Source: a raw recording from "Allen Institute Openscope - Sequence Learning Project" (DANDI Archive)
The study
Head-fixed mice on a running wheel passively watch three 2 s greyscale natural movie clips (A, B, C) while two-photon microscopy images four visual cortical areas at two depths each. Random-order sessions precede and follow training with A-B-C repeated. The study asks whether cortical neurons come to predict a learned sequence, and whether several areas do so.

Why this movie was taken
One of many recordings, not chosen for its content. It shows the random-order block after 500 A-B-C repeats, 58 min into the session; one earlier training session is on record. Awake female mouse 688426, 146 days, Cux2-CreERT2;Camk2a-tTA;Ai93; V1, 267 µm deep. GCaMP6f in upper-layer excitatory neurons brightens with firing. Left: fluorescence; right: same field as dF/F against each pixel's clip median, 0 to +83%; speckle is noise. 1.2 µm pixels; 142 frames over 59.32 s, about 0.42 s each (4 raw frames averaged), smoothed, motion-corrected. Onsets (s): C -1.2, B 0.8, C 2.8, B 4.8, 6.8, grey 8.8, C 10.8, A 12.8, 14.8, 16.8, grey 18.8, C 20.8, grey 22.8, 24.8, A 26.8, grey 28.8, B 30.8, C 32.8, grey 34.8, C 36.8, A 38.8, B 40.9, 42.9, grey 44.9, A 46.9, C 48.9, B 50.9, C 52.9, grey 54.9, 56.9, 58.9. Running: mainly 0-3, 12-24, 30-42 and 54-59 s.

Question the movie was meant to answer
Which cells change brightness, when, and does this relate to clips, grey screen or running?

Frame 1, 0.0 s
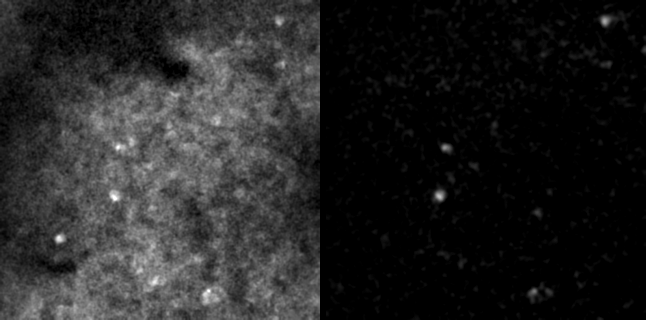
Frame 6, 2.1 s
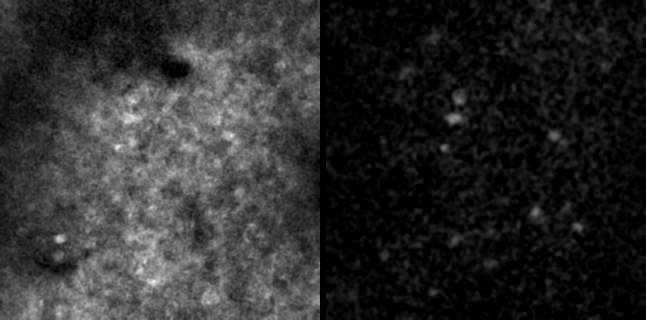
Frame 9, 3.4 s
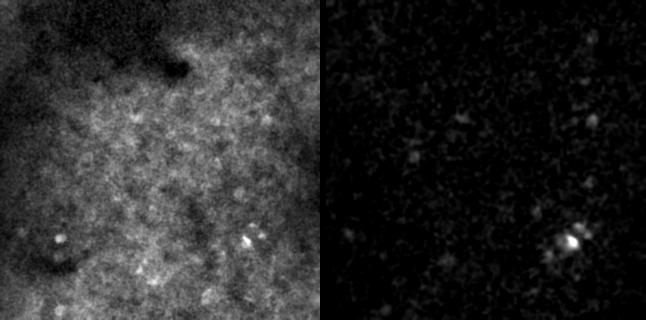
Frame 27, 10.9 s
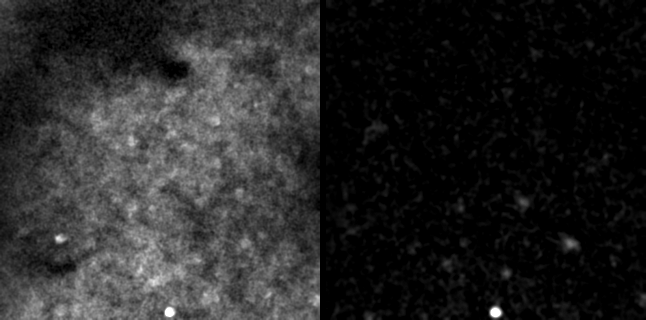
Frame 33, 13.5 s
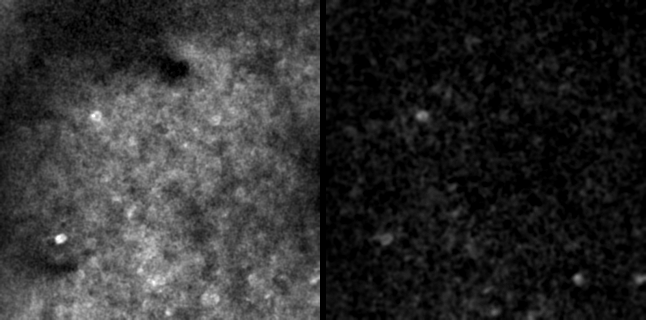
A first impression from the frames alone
One layer 2/3 cell marks a late moment of clip C, across running, rest and different preceding clips. Seen in frames: the soma lights 1.2 to 1.5 s into five of eight C clips (about 0.0, 4.2, 22.3, 38.3, 50.1 s) and in no other clip, with amplitude from none to strong. Running and stillness are both represented, and the predecessors were not only B. A soma at its site reportedly fired at a similar phase before training. Established: movie responses in V1 are often brief, fixed in time and variable in strength. Inference: visual feature locking with variable gain, probably not learned prediction. Selecting one site among many is the main weakness.

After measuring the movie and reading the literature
One visual cell marks one movie moment
One nerve cell in a mouse's visual cortex lit up a little over a second into one short film clip in five of its eight showings, and at the same moment in two of five showings five days earlier, before the mouse was trained on the clip order.

What could not be tested comes first: the trained A-B-C block, the whole session, the clip frames, gaze and pupil were not available. The visual cause is therefore inferred, from one cell in one mouse.

Observation. The soma left of centre (x 113, y 196) brightened in 5 of 8 showings of clip C, peaking 1.16-1.50 s after onset, by 18-62%; one further showing was doubtful (10%) and two gave nothing. At that phase it responded in 0 of 22 showings of A, B and grey. Using the reader's own phase and only fully recorded clips gives p 0.00005, and a window early in the clip gives nothing (p 0.28). The signal is soma-confined, the surround is flat, shift is at most 0.2 px and no frames repeat. Averaging and the median baseline blur time and amplitude but cannot lock peaks to one clip.

Selection was the reader's stated weakness. Among about 180 sites this is the most stimulus-locked. Correction across sites, clips and phases gives p 0.002-0.020 in six versions and 0.12 in a seventh. The better test is the same field five days earlier, before training: the local pattern matches at r 0.94-0.96, and the soma's two largest events fall at 1.28-1.29 s of C, in 2 of 5 showings (p 0.002, 0.016 at worst when the ROI is moved). Picked blind in that movie alone it would reach only 0.079.

Explanation. A feature about a second into clip C drives the cell with variable gain. Learned prediction fits poorly: the phase predates training, and after B, the trained predecessor, 1 of 3 showings was clear, against 3 of 4 after A or grey. Running is not needed: two clear responses came at rest, two or three with running. Running, order and interval did not explain the amplitude, but with 7-8 clips these are weak tests.

Limits. A second soma shares the preference less cleanly, so the cell is not unique. Only 29 of 167 sites repeat between the two days. Larger responses after training, in one cell chosen afterwards, do not show learning. Separately, 27 consecutive items of the 'random' list recur in the same mouse's movie of the previous day, which analysts of order effects should know.

Literature. No paper of this dataset was found. PMC8397750 reports the same kind of response: sparse, precisely timed V1 movie episodes with unstable gain. PMC8397766 and PMC10619982 cover persistence across sessions and tuning during immobility. The observation and its interpretation hold, and nothing beyond another example is new.

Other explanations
Learned prediction of A-B-C (about 4%): for, 500 repeats came first; against, same phase before training, and after B, the trained predecessor, only 1 of 3 C clips is clear, against 3 of 4 after A or grey. The trained block itself is not available. 
Chance selection of one site (about 2%): for, corrected p reaches 0.12 in one version; against, 0.002-0.020 in the others and the second movie. 
Running or arousal burst (about 2%): against, clear responses at 0 cm/s; at least one absence while running (32.8 s; the 10.8 s clip straddles run onset). Pupil unmeasured, so arousal may still set the gain. 
Gaze deciding which showings work: untestable, would modify the explanation, not replace it. 
Motion, focus, neuropil (under 1%): soma-confined, surround flat. The remaining few percent is unassigned. 
Uniqueness is not claimed: a second soma (x 208, y 291) correlates at r 0.53 and prefers mid-to-late C in both sessions, less cleanly.

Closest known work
PMC8397750 (opened, passages): nearest. Mouse V1 layer 2/3, repeated natural movie; sparse episodes precise in time with unstable gain across weeks. Same phenomenon; differs in GCaMP6s, one 30 s movie, many trials, no sequence training or shuffled clips. PMC8397766 (opened, passages): response events persist, appear or vanish across sessions; pupil size correlates moderately with gain. PMC10619982 (opened, passages): movie-fields in nearly all visual units, intact in immobility; electrophysiology. PMC10849505 (opened, passages): V1 layer 2/3 sequence training with images biases activity towards predictive stimulus-locked firing; here the locking precedes training. What is left as new: only another example, with clips in shuffled order.

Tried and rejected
Running, order and time since last C as causes of amplitude: no relation, n 7-8. In my first version I wrote of failures while running in the plural; only 32.8 s is clear, since 10.8 s straddles run onset and the doubtful 52.9 s clip is near rest. Stability as the rule in this field: same-site profile r averages 0.13 against 0.02 for different sites, target 0.78, 3rd of 167; 29 of 167 sites (17%) keep their preferred bin at p<0.05, 5% expected. The order as freshly random: 27 consecutive items are identical in this movie and the same mouse's LM movie a day earlier, so that list was reused at least in part; the pre-training stretch shares at most 3 consecutive items.

